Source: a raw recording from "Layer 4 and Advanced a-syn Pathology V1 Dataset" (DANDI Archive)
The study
Alpha-synuclein preformed fibrils, which seed Lewy-like aggregates, were injected into mouse primary visual cortex (V1). Neuronal calcium was then imaged in vivo, in layer 4 at 3-6 months and in other mice at an advanced stage of pathology.

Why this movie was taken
It is one of many runs collected to follow activity after injection; it was not chosen for what it shows and may be uneventful. This is a spontaneous run in a live Scnn1a-Cre:GCaMP8s mouse, 5 months after injection; the file does not say whether it received fibrils or was a control. Two-photon imaging of GCaMP8s, mainly in layer 4 excitatory neurons, which brightens when they fire; aggregates are not labelled. Left: fluorescence, fixed contrast. Right: dF/F in the same field, against each pixel's 30th percentile in this clip, black 0% to white +86%; speckle is noise and embossed edges are motion. The 150 frames cover 59.6 s, 0.4 s apart, each averaging four raw 10 Hz frames (1556-2155 of 3000), so fast events are blurred. Frames were rigidly aligned, downsized and smoothed; bleaching was not corrected. Scale not recorded; the picture may be rotated or mirrored.

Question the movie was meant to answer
What spontaneous calcium activity, if any, do these neurons show, and how is it distributed across cells and time?

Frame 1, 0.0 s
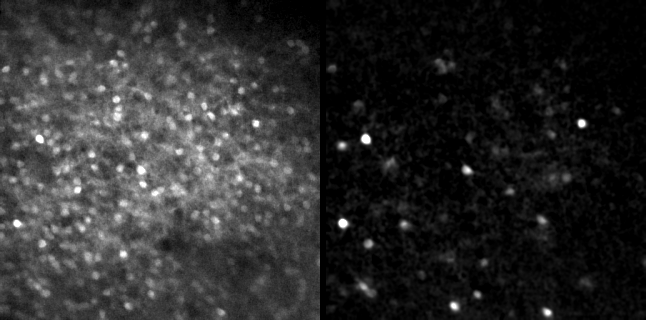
These are layer 4 excitatory neurons of V1, packed as hundreds of small somata in a diffuse glow of labelled dendrites and axons. The dark patches are probably blood vessels or their shadows. Layer 4 is the main target of visual thalamic input, and its cells also excite one another while local inhibitory neurons, unlabelled here, restrain them. When a cell spikes, voltage-gated channels admit calcium, which binds GCaMP8s and brightens it; pumps and buffers then clear the calcium. In other work, seeded alpha-synuclein aggregates have been linked to synaptic loss and altered excitability, but this animal's treatment is unknown and no aggregates are visible, so this run can only describe ongoing firing.

At this moment the network is sparsely active. Roughly a dozen somata stand clearly above their own baseline, a few at the top of the dF/F range, so these cells have probably just fired bursts of spikes. They are scattered, with quiet cells between them, and the surrounding neuropil stays near baseline, which argues against a field-wide synchronous event now. Several somata that are bright in raw fluorescence barely register in dF/F; they probably hold more indicator or a steadily higher calcium level. Fainter, blurry patches may be neuropil or out-of-focus cells.

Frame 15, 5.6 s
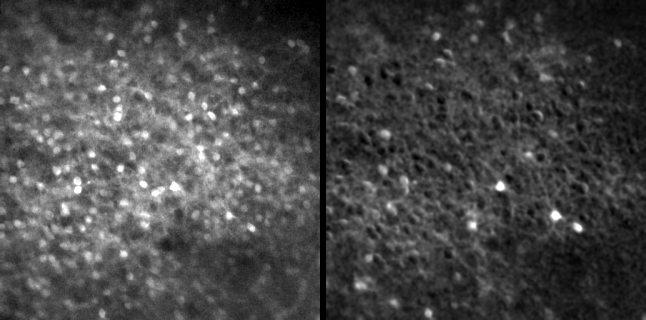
Activity passes from one small set of neurons to another while most cells stay near baseline. The cells that were brightest at the start fade in place, some over 3 to 4 s and others faster. In other work GCaMP8s decays from brief firing in under a second or so, so the slowest fades probably reflect large calcium loads or some continued spiking.

Meanwhile other somata take over at different times: one near 2.8 s, another around 3.6 to 4.8 s that briefly shows a short process, probably a proximal dendrite. By 5.6 s a new group is strongly active. One of its cells was already bright at 4.8 s, its neighbour climbs from faint, and a third rises within 0.8 s. Such staggered onsets suggest separate bursts, though shared input cannot be excluded.

The neuropil also brightens across the field, by about 16% at 1.2 s and 22% at 5.6 s. Embossed cell edges show a small sideways shift both times, but nearly every soma brightens along with its surroundings, which loss of focus would not produce. Shared synaptic input or a common brightness change fits better.

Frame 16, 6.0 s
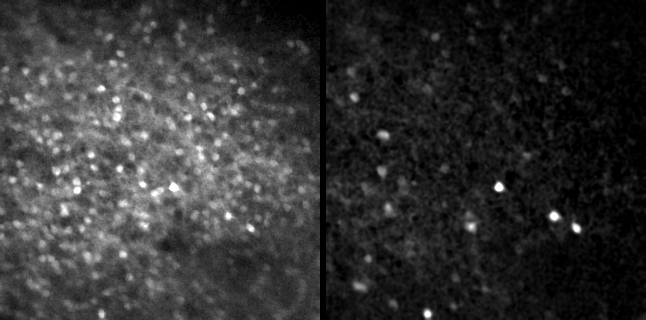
The three strongly active neurons keep their high calcium while the field-wide glow fades, which separates sustained somatic firing from a brief signal shared by the whole field. The neuropil drops from about 22% to 8% above baseline within 0.4 s and stays slightly raised mainly on the left. The embossed cell edges vanish in the same step, so the tissue probably moved, but a small sideways shift cannot brighten every region at once. GCaMP8s is fast enough for a short shared neuropil signal, with a half-decay near 0.2 s in fly neurons (PMC10060165), so a brief population signal remains possible, as does a common brightness change.

The three cells stay near the top of the dF/F range, so they are probably still spiking or have yet to clear a large calcium load. Another soma, at the edge of the field and far from them, brightens even as its surroundings darken, so it has probably just fired more spikes. A few cells on the opposite side stay moderately raised, while most neurons remain quiet. Strong firing is still sparse and scattered.

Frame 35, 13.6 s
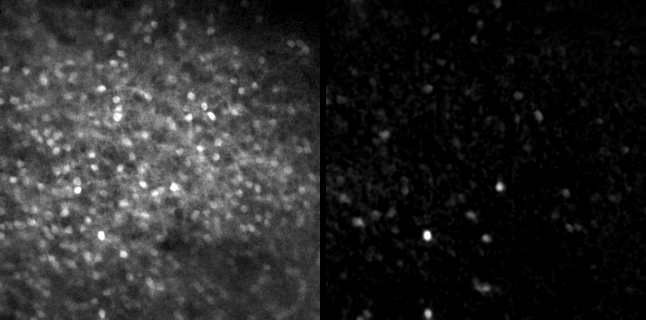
The three neurons that fired strongly now part ways, so their shared activity did not bind them into a lasting group. The neighbouring pair fades in parallel through 7.2 and 8.4 s and is almost at baseline by 13.6 s, as expected if firing stopped or slowed and calcium was pumped out. The third cell also dims until 9.6 s but is back near the top of the range by 10.0–10.4 s; clearance alone cannot raise calcium, so it has probably fired a new burst.

Another soma shows a moderate rise at 10.4 s, fades by 12.0 s, then jumps at 12.4 s and is among the strongest at 13.6 s, which suggests repeated bursts. The cell at the field's edge stays raised in every sampled frame, probably from sustained or repeated firing.

The neuropil swings more than the somata. It dips below baseline with most cells at 9.2–9.6 s, rebounds across the field at 10.0 s without an obvious sideways shift, glows in an upper-left patch at 12.4 s, and brightens everywhere by about 20% at 13.2 s before falling back by 13.6 s. The local patch fits synaptic input; the field-wide steps could be shared input or common brightness changes.

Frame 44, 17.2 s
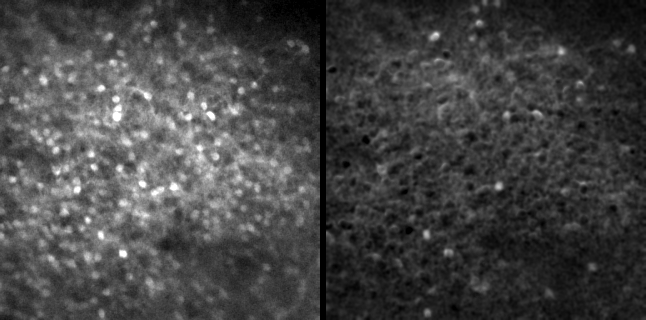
Layer 4 winds down as its most active neurons clear calcium without much replacement firing. The strongest soma at 13.6 s fades over about 3 s and is only modestly raised by 16.8 s; its bright neighbour toward the middle of the field and the cell at the field's edge also dim. Such slow, unsynchronised declines fit large calcium loads or spiking that tapers rather than stopping abruptly. By 15.2 s few somata remain above baseline, so this is a lull. One exception is a soma near the strongest cell, which begins to rise by 16.0–16.8 s, before the field changes, and has probably fired a few spikes.

At 17.2 s the whole neuropil brightens by about a fifth within 0.4 s, and crescent-shaped cell edges show that the tissue shifted sideways. About one soma in ten brightens much less than its surroundings and looks like a dark hole, but almost none falls below its own baseline, so loss of focus is a poor explanation. Shared synaptic input or a common brightness change could produce the glow. A few somata rise more than it does and may be firing. If the mouse itself moved, arousal could have raised firing; this frame cannot show it.

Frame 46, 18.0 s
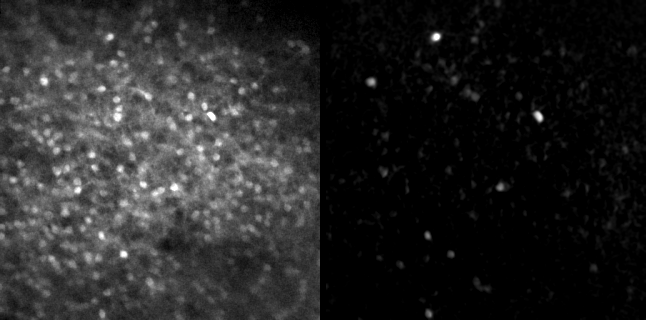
Three widely separated layer 4 neurons have probably fired strong bursts, and their calcium stays high as the field-wide glow collapses. Two were only partly raised at 17.2 s and reach the top of the dF/F range by 17.6 s, one of them with a short process that is probably a proximal dendrite. The third becomes distinct at 17.6 s and stays bright at 18.0 s. Their signals outlast the glow, so these cells are likely active. Several spots near the upper and far edges fade within a few tenths of a second; brief firing or local tissue displacement could do this, and one of them had started to rise at 16.8 s, before the glow, which favours firing.

The neuropil dims in two steps, through about 10% at 17.6 s to baseline at 18.0 s, so any shared signal was brief. The near-coincident onsets within the glow could reflect shared input or arousal, but three cells and one episode cannot show this. A few other somata dim but stay modestly raised, probably clearing calcium, and most neurons remain quiet.

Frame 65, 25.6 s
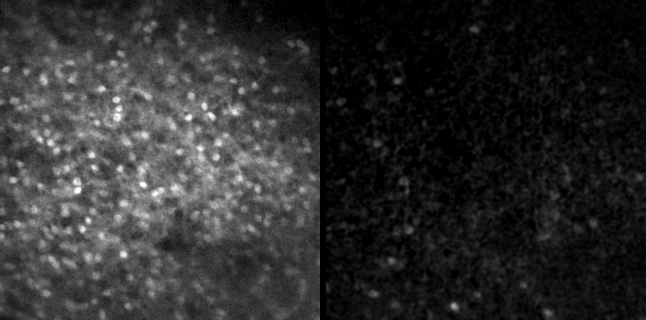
The three neurons that became active together at 18.0 s separate, and layer 4 slides into another lull. The one nearest the middle of the field has lost about half its signal by 19.2 s and is near baseline by 20.4 s. The left-hand cell brightens further by 18.8 s, probably from additional spikes, and the third stays near the top of the range; both then fade to about a quarter of their peak by 22.0 s. Similar onsets but different decays suggest that any shared input or arousal did not hold them in a common firing pattern. The edge cell that was active from 6 s peaks again at 20.0 s, probably with a new burst.

The neuropil glow moves around the field: a patch covers the region around two of the three cells at 19.2 s, and weaker glows favour the right side at 20.0 and 21.2 s. Such changing, regional patterns fit local synaptic input better than a uniform brightness change.

Firing then moves to two somata near the lower edge, quiet at 20.4 s and bright at 21.6 s. Both were also strong at 0.0 s. One then declines slowly; the other brightens again at 23.2 and 24.4 s, probably with new bursts. By 25.6 s few cells are raised, most of them weakly.

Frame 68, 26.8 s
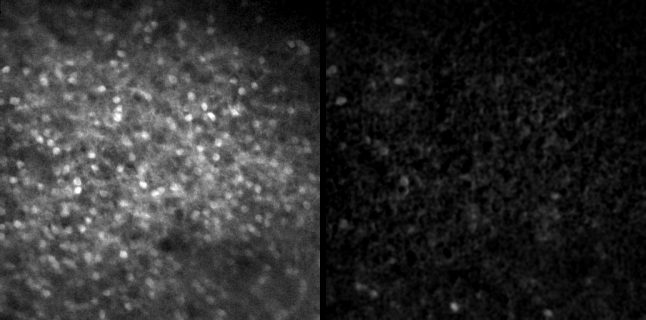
Layer 4 stays in its lull, with no new strong burst in any neuron. A soma near the lower edge, probably the one that had been firing through 24.4 s, stays modestly raised throughout and is slightly dimmer by 26.8 s. It is probably clearing the last of its calcium or still spiking at a low rate. A soma at the left edge, faint at 25.6 s, stands out more at 26.4 and 26.8 s and may have fired a few spikes, but the rise is small. Other weakly raised cells fade or flicker without a clear pattern.

The neuropil and most cells darken together at 26.4 s and recover by 26.8 s. A brief pause in shared input could lower neuropil calcium, but such a uniform drop and return within single frames more likely reflects a small focus or brightness change. It is therefore not good evidence of network silencing followed by reactivation.

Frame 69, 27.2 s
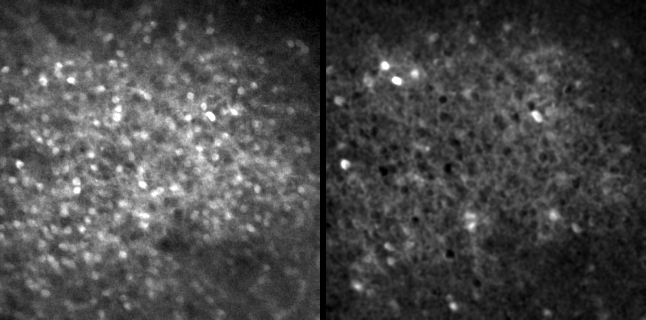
Layer 4's lull breaks off as the neuropil brightens everywhere and a scattered set of neurons probably fires. Within 0.4 s, two somata at the upper left reach the top of the dF/F range with a weaker neighbour beside them, while one at the left edge and another toward the right also become bright; the last is the cell nearest the middle that fired at 18.0 s. A close pair below the middle of the field rises less. About 16 of some 310 somata stand more than 30% above their own baseline after local neuropil is discounted, against none or a few just before, so somatic activity remains sparse but has clearly grown.

The neuropil rises by about 23% in every region. Nearly all somata gain raw fluorescence with it, and the dark holes are the minority that gain least, so loss of focus does not explain the glow. A brief shared synaptic drive would fit both the neuropil and the recruited cells; a common brightness change could also lift everything at once. Movement-linked arousal is possible but unproven. Signals that outlast the glow would be stronger evidence of firing.

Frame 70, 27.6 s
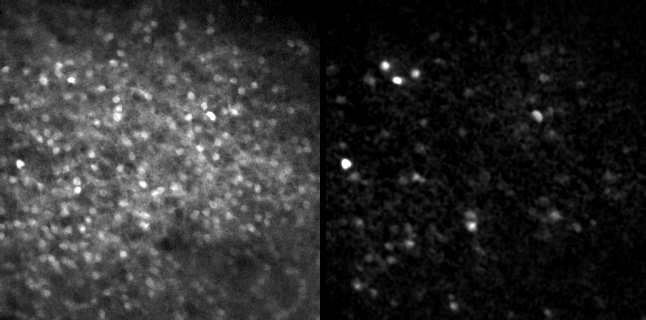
A small, scattered set of layer 4 neurons keeps its calcium high as the field-wide glow collapses, so these cells have probably fired bursts. The two upper-left somata stay near the top of the dF/F range and their weaker neighbour remains bright. The left-edge soma strengthens in raw fluorescence as well, and the lower cell of the central pair also rises, probably from further spikes. The cell toward the right stays raised but dims a little, probably through early clearance and loss of the shared brightening.

The neuropil returns to near baseline within 0.4 s, and the dark holes at quiet somata disappear with it. So short a glow fits a brief synaptic volley reported by a fast indicator, or a momentary brightness change; it shows only that the field-wide signal is shorter than the firing of these cells.

As after 5.6 and 17.2 s, several cells are bright when a glow ends. Recurrence makes a link between shared drive, arousal and firing more plausible, but without a behavioural record it remains a guess. Most neurons stay quiet.

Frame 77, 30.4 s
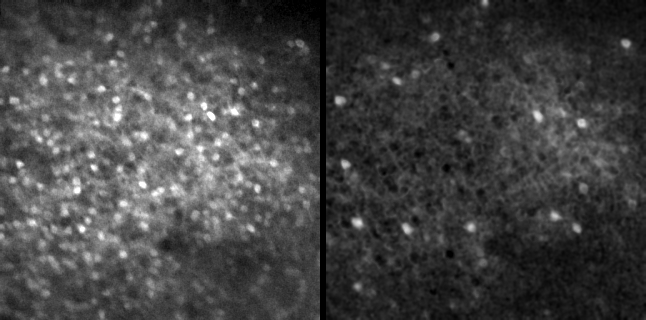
Layer 4 passes from one scattered group of active neurons to another while the neuropil brightens twice. The upper-left trio loses most of its signal by 28.8 s, while the left-edge soma declines more slowly, as expected if bursts ended and calcium was cleared. The cell toward the right dims in parallel but jumps again at 29.2 s, together with a modest neuropil rise of about 12%, and stays high, so it has probably fired a new burst. A lower-right pair strengthens by then, and two left-sided somata become distinct by 30.0 s.

At 30.4 s the neuropil brightens by about 20% overall and nearer 30% around that right-hand cell, as another nearby soma and one at the upper right emerge. There is almost no sideways displacement, and hardly any soma falls below its baseline, so movement is a weak explanation. The regional peak makes shared synaptic input more plausible than in the earlier, more uniform glows.

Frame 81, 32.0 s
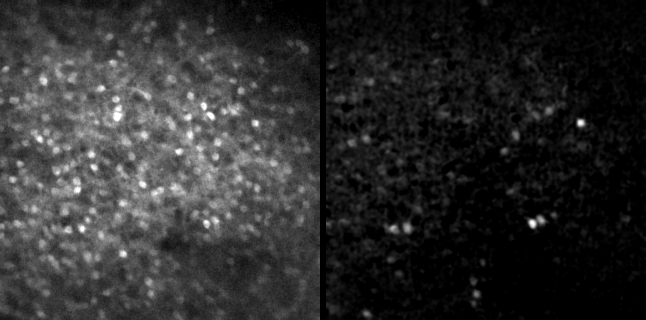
Layer 4 produces its broadest burst so far, strongest on the right but reaching cells across the field, and then falls quiet within about a second. At 30.8 s about 25 of some 310 somata stand more than 30% above their own baseline after local neuropil is discounted. Two cells right of the middle jump from near baseline to strong signal, and a soma farther right that was bright at 0.0 s reaches the top of the range. Far-left and lower cells join, among them two more that were bright at 0.0 s. About half remain above that level at 31.2 s and six at 32.0 s, including a lower-right pair that has replaced the earlier one. Staggered onsets could reflect local excitation or uneven shared input.

The neuropil rises by about 24%, and by a third on the right, is still up by about 22% at 31.2 s with almost no tissue displacement, and is mostly gone at 31.6 s. Embossed edges at 30.8 s show some movement, but its duration and regional peak make this the best candidate for shared synaptic input. Whether the recruited cells exceed chance depends on how much of the shared brightening is calcium.

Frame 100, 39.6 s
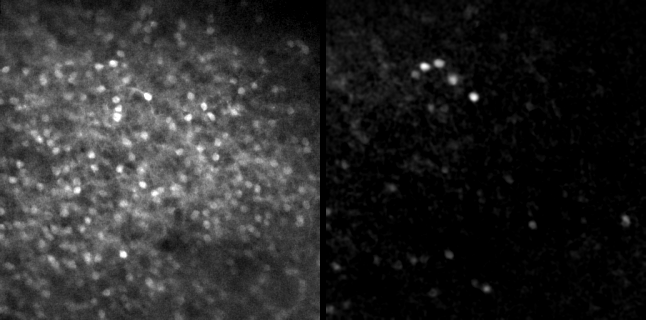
A local cluster of layer 4 neurons becomes active and stays so for several seconds, the most sustained grouping so far. It follows a quiet spell: after the broad burst the neuropil and most somata sink about 10% below baseline from 32.8 to 33.6 s, longer than the single-frame dip at 26.4 s. Reduced network drive after the burst could do this, as could a brightness change. By 34.0–34.4 s a soma at the upper middle is bright with thin processes on either side, probably dendrites invaded by back-propagating spikes. It and a neighbour dim by 35.6 s, then climb to the top of the range by 36.8–37.2 s, so they have probably fired again.

That second rise coincides with a field-wide neuropil glow of about 17% at 36.8 s, with little displacement. Cells farther along the same arc, faint at 34.4 s, strengthen after it, one jumping at 37.6 s and staying high at 38.4 s when the neuropil is below baseline, which supports real firing. The cluster remains raised at 39.6 s, with the first neighbour fading. Shared input or mutual excitation could produce this staggered recruitment, but one episode cannot distinguish them. Elsewhere only a few cells are weakly active.

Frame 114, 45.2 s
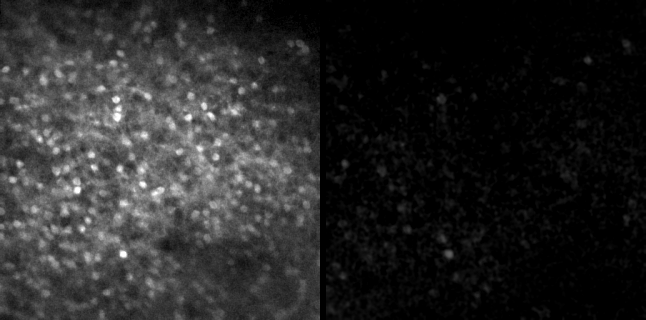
The arc of layer 4 neurons winds down almost as a unit, and the network enters another lull. Its brightest cells lose much of their signal by 40.4 s, then stay modestly raised through 43.2 s before nearly disappearing by 44.4–45.2 s. A single brief burst should clear faster with GCaMP8s, so the long tail probably reflects tapering spiking or a large calcium load. The roughly parallel decline fits a shared drive being withdrawn, but similar clearance in separate cells would look much the same.

Elsewhere, a soma in the lower part of the field strengthens between 40.4 and 41.6 s, probably with new spikes, then fades gradually and is among the few still visible at 45.2 s. A right-edge soma stays raised until 43.2 s and is nearly gone by 44.4 s.

The embossed texture at 43.2 s marks another tissue movement, this time without clear new strong bursts in the sampled frames, which weakens the suggested link between movement and firing.

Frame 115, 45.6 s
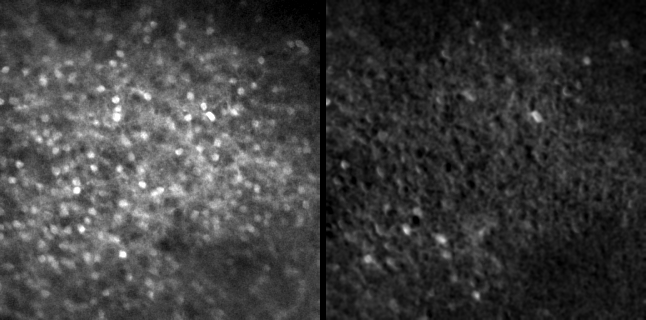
Layer 4's lull is interrupted by a brief field-wide neuropil glow, with at most a few neurons firing beneath it. Within 0.4 s the neuropil brightens by about 15% while some quiet somata stand out as dark holes. One lower-left soma shows as a bright spot beside a black one, as expected from a cell displaced between positions, so the tissue moved sideways. Displacement alone cannot brighten every region, however, and almost no soma falls below its own baseline; at 43.2 s a similar shift brought little glow. Shared synaptic input or a common brightness change therefore remains more likely, perhaps accompanying the movement.

The best candidate for real firing is a soma right of the middle, near baseline at 45.2 s and now the brightest in the field; it also gains raw fluorescence, but its stretched outline shows that motion contributes. It sits where a cell fired at 18.0 and 29.2 s. Two lower-left somata, already weakly raised at 45.2 s, strengthen and may have added spikes. The cell that was brightest in the lull dims, through clearance or displacement. A faint diffuse patch near the lower middle could be local neuropil input, but is too weak to tell. Signals that outlast the glow would support firing, as after 5.6, 17.2 and 27.2 s.

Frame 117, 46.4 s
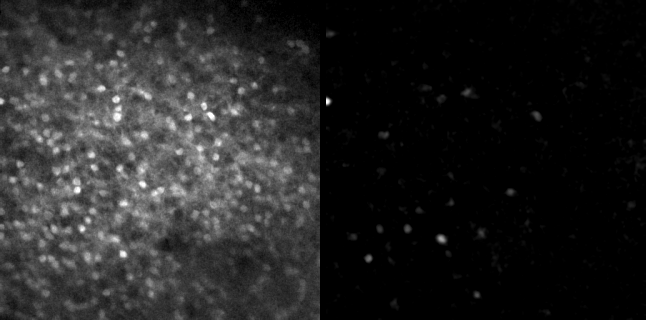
A few scattered layer 4 neurons keep their calcium raised as the field-wide glow collapses, so some firing did accompany this episode. The clearest is a soma at the left edge, which jumps to near the top of the dF/F range by 46.0 s and stays bright at 46.4 s while everything around it darkens; it has probably fired a burst. The lower-left soma already raised in the lull also strengthens at 46.0 s, probably with added spikes, then dims.

The cell right of the middle outlasts the glow, briefly with a short process that may be a proximal dendrite, which supports real firing there. It fades by 46.4 s, but the neuropil and most cells dim too, to slightly below baseline, so clearance may be only part of that loss. The faint lower-middle patch shrinks to a small, weak spot, more like a cell or process than broad synaptic input. The dark hole beside the displaced soma disappears, so the sideways shift was brief. Activity remains sparse.

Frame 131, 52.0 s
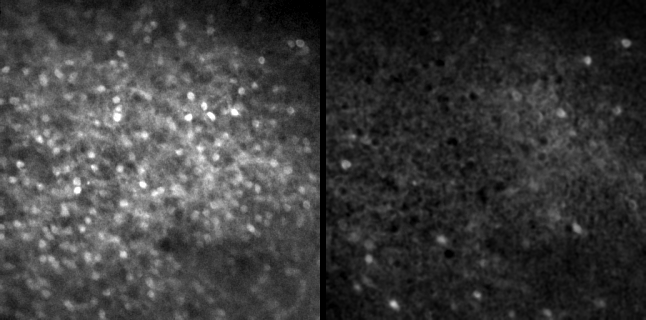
A loose group of layer 4 neurons in the lower-left part of the field fires and then winds down, before activity moves to the opposite side. Several of these cells strengthen together at 47.2–47.6 s, with a modest neuropil glow of about 10%, and remain bright at 48.4 s while the upper field stays dark, so a uniform brightness change cannot explain them. Most fade over 1 to 3 s, as expected once bursts end. One soma near the lower edge stays bright through 52.0 s, probably from continued spiking. The left-edge soma that fired at 46.0 s also clears, and by 51.2 s few cells remain active.

At 52.0 s the neuropil brightens, by about 20% on the right against 11–14% on the upper and middle left, where firing is scarce. Several quiet somata toward the upper right become bright; one also gains raw fluorescence. This regional pattern resembles 30.4 s, and there is almost no displacement, so shared synaptic input is plausible; the dark holes on the left are mainly cells that brighten less. A lower-right soma was already raised before the glow, so its firing is better supported.

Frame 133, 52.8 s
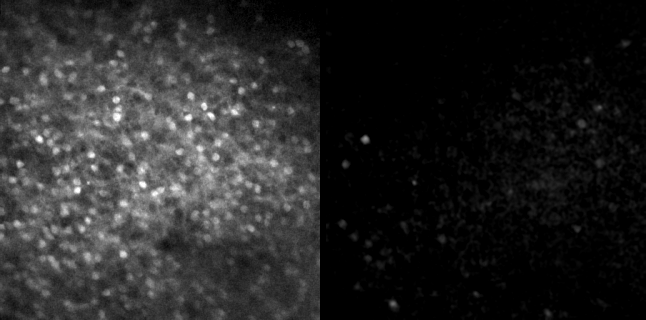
Layer 4 falls back to sparse firing as the field-wide glow collapses, but a faint remnant on the right suggests that shared synaptic input contributed there. By 52.4 s the neuropil is near baseline over much of the left and the dark holes have gone. On the right a weak, patchy glow of a few percent persists through 52.8 s, with two somata there becoming distinct at 52.4 s and staying modestly raised. Lingering local input fits this, because the tissue is nearly still.

The upper-right somata that stood out at 52.0 s lose most of their signal within 0.4 s, as fast clearance after a few spikes or the end of the shared brightening would produce. One left-sided soma becomes strong at 52.4 s and gains raw fluorescence while its surroundings darken; it has probably fired a burst, and is already dimming by 52.8 s. It sits where one of the brightest cells fired at 0.0 and 30.8 s. The soma near the lower edge fades but remains raised.

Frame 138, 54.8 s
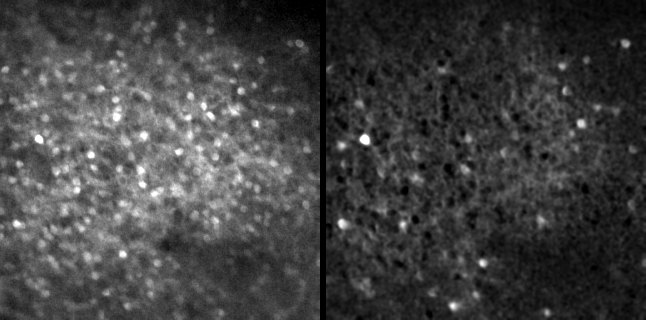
Layer 4 moves from a brief lull into renewed firing, and many of the neurons recruited are those that were active when the clip began. The left-sided soma that fired at 52.4 s dims through 53.6 s, then climbs from 54.0 s to the top of the dF/F range by 54.8 s and gains raw fluorescence. Clearance cannot reverse itself, so it has probably fired a second, stronger burst. A right-sided soma strengthens by 53.6 s and stays raised, a left-edge cell strengthens from 54.0 s, and lower cells emerge by 54.4 s. The left, right and left-edge cells, and a soma near the lower edge that becomes clear at 54.8 s, were all bright at 0.0 s. This return of a widely spread set suggests a coactive group driven by common input, though a few highly excitable cells could also coincide.

The neuropil is slightly raised on the right from 53.6 s and jumps by nearly 20% everywhere at 54.8 s. Dark holes mark somata that brighten less, but hardly any fall below baseline, so loss of focus is not the main cause. Because several cells were active first, the glow did not create this episode, though a rising shared drive or arousal could underlie both.

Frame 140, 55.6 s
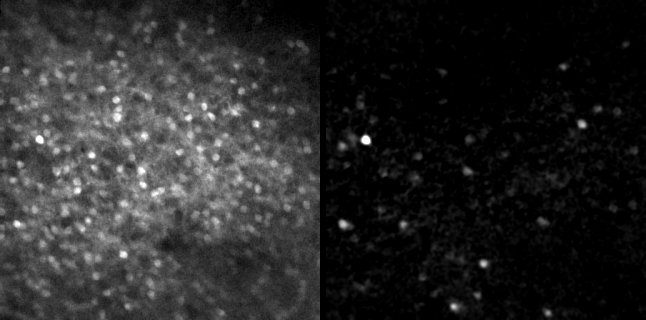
The recruited layer 4 neurons keep their calcium high as the field-wide glow collapses, so several of them were probably firing, and together they reproduce the pattern of the opening second. Of the 13 somata most active then, nine are active again between 54.4 and 55.6 s, although hardly any were during most of the time between. The left-sided soma stays at the top of the dF/F range, so its second burst has outlasted the glow, through continued spiking or a large calcium load. The left-edge cell, the right-sided soma and the lower cells also persist with modest dimming. The soma near the lower edge is still raised, making it a stronger firing candidate than I suggested at 54.8 s. In other work, layer 2/3 ensembles in mouse visual cortex also recur spontaneously (PMC8376248).

By contrast, a soma toward the upper right that had been raised since 53.6 s loses most of its signal by 55.2 s and another nearby disappears, probably as brief firing clears.

The neuropil falls in two steps, and the dark holes are lost as it fades. Embossed edges at 55.2 s show some displacement. A very faint patch remains right of the middle, too weak to establish local synaptic input.

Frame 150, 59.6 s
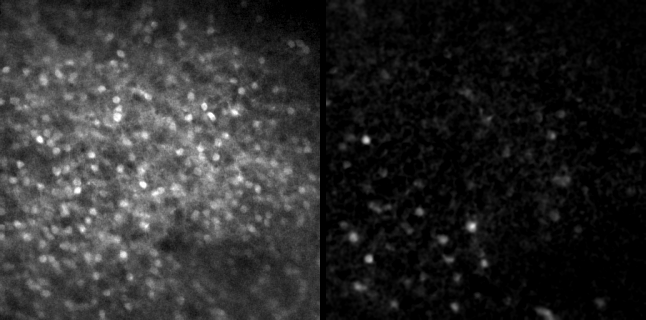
The layer 4 neurons that fired together, many of them also active at 0.0 s, now clear their calcium at different rates, while other cells in the lower-left part of the field take over. The right-sided soma and the left-edge cell hold their signal until 56.8 s, then fade to near baseline by 58.8–59.6 s. The left-sided soma stays at the top of the dF/F range through 58.0 s and is only moderately raised by 59.6 s. A plateau that long, over 3 s, probably needs continued spiking, with clearance dominating once firing tapers.

Several lower-left somata emerge gradually from 57.6–58.8 s, and one below the middle of the field, faint at 58.8 s, is among the brightest at 59.6 s, probably after a new burst. The neuropil brightens by 11% at 56.0 s and 15% at 59.2 s, with embossed edges, and more weakly toward the upper left near 58.0 s; none brings a comparable jump in the somata.

The clip thus ends as its opening group, assembled again after nearly a minute, disperses into sparse firing that shifts among cells. Without treatment information or a comparison animal, this pattern cannot be linked to alpha-synuclein pathology.

